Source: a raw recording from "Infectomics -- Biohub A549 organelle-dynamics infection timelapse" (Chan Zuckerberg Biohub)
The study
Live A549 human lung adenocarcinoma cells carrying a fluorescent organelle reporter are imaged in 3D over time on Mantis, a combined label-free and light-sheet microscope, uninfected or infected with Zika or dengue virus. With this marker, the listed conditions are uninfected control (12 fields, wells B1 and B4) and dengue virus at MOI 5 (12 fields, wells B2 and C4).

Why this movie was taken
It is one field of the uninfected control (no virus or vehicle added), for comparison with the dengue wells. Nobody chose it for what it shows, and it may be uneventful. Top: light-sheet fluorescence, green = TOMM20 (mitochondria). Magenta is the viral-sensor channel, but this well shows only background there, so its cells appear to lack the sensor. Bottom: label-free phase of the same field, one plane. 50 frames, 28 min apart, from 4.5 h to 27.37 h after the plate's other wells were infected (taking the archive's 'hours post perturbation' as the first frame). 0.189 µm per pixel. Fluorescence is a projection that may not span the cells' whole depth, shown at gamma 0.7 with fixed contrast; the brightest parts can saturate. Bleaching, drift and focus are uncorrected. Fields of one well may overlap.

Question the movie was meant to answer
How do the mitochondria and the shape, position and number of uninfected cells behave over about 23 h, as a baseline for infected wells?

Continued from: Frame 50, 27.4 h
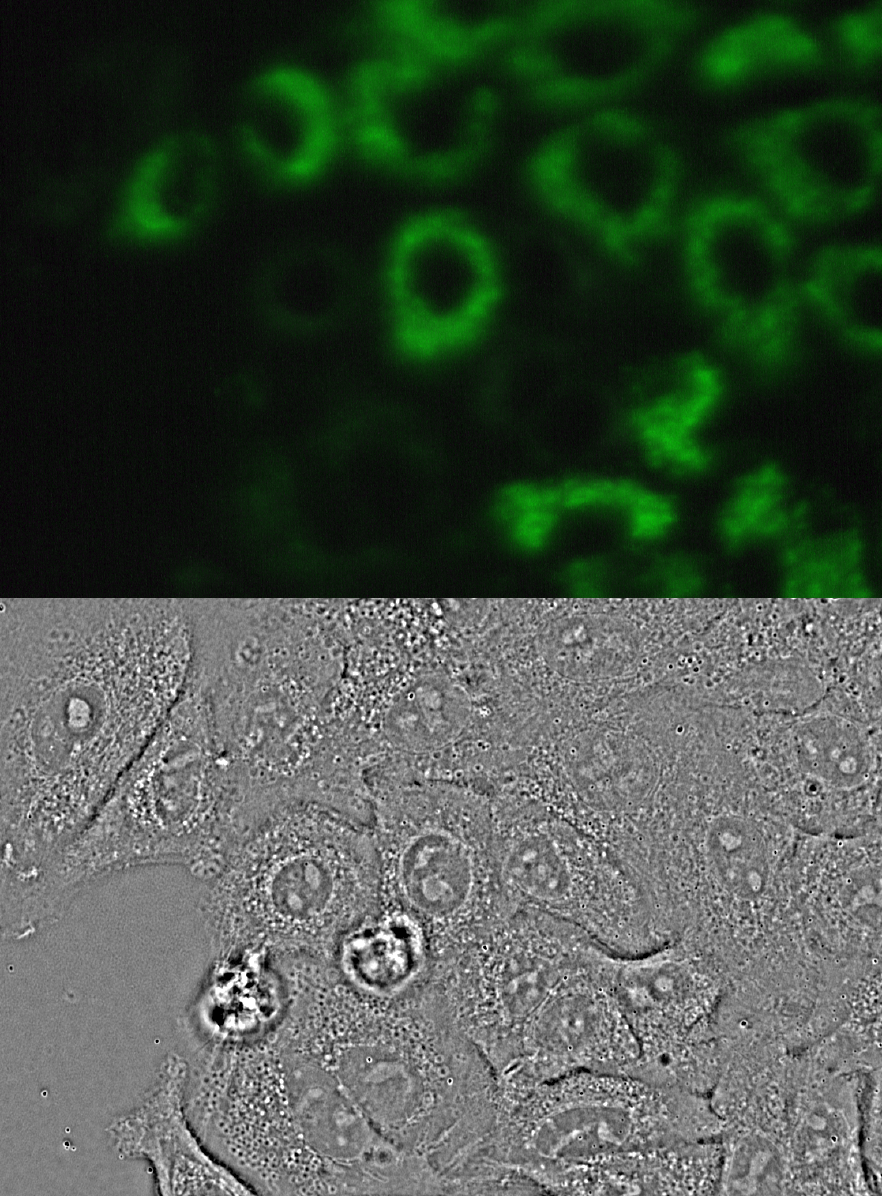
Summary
A549 cells spread, crawl and divide to fill space, while their mitochondria follow cell shape and the cell cycle. At 4.5 h all cells in view are in interphase, and TOMM20-positive cells carry dense perinuclear networks of tubules or short rods. I counted about thirteen divisions: roughly nine by 11.5 h, then one each near 15.2, 20.4, 22.2 and 26.4 h, with possible extra ones cut by the field edges. Cells usually round and split within about an hour, and daughters flatten within another, although one pair born at 8.7 h stays nucleus to nucleus to the end, so its cytokinesis may be incomplete. Mitotic mitochondria become short pieces dispersed through the rounded cell, often around a cleared centre, and both daughters inherit a share where visible. Between mitoses, cells close gaps and networks lengthen, arch or close into rings, probably as microtubules reorganise. Two unlabelled sister cells, born at 6.8 h, collapse into blebs between 20.8 and 21.8 h, probably by apoptosis. Their corpses condense but persist to 27.4 h, while labelled neighbours keep their networks. The island ends more continuous, with daughters filling its left edge.

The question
The movie answers this partly. Uninfected cells proliferate, crawl into gaps and continually reshape their mitochondria without sustained, field-wide fragmentation; 4.5, 12.9, 17.6 and 23.2 h show this. Divisions at 6.4–11.5, 14.8–15.2, 19.9–20.4 and 26.0–26.4 h show that rounding and short mitochondria are normal, so neither alone indicates infection. Death also occurs here (21.3–21.8 h), but both cells belong to one lineage. Net cell number is not settled, because cells cross the field edges. Brightness and network length are also unreliable, since cell thickness alters the signal and defocus erases tubules at 27.4 h. One field cannot give baseline rates or a dengue comparison.

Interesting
1. Daughters rebuild networks at different speeds. One made a perinuclear ring within about an hour (8.2 h), whereas a sister born at 15.2 h was still assembling one at 19.9 h. Confinement or centrosome position may set the pace. I am confident of the difference, not its cause. Test: track centrosomes and microtubules in cells on micropatterns.

2. The two cells that died were sisters, collapsing within about an hour of each other some 14.5 h after birth, and their corpses remained over five hours. A defect inherited from the mother would explain such timing, and A549 sisters exposed to a toxin tend to die in the same manner [PMC6039982]; local stress, death signalling between touching cells or chance remain possible. Death and kinship are clear; cause and apoptosis are uncertain. Test: follow lineages across control fields with caspase, membrane-integrity and DNA-damage reporters, comparing sisters with unrelated neighbours.

3. Divisions here clustered before 11.5 h, then became sparse. This is probably local chance or lineage structure rather than a response of the whole culture, because another uninfected field of the same well kept dividing, with about six divisions by 11.5 h and at least eight later. My confidence is moderate from two fields. Test: FUCCI cell-cycle reporters across fields, varying density and illumination.

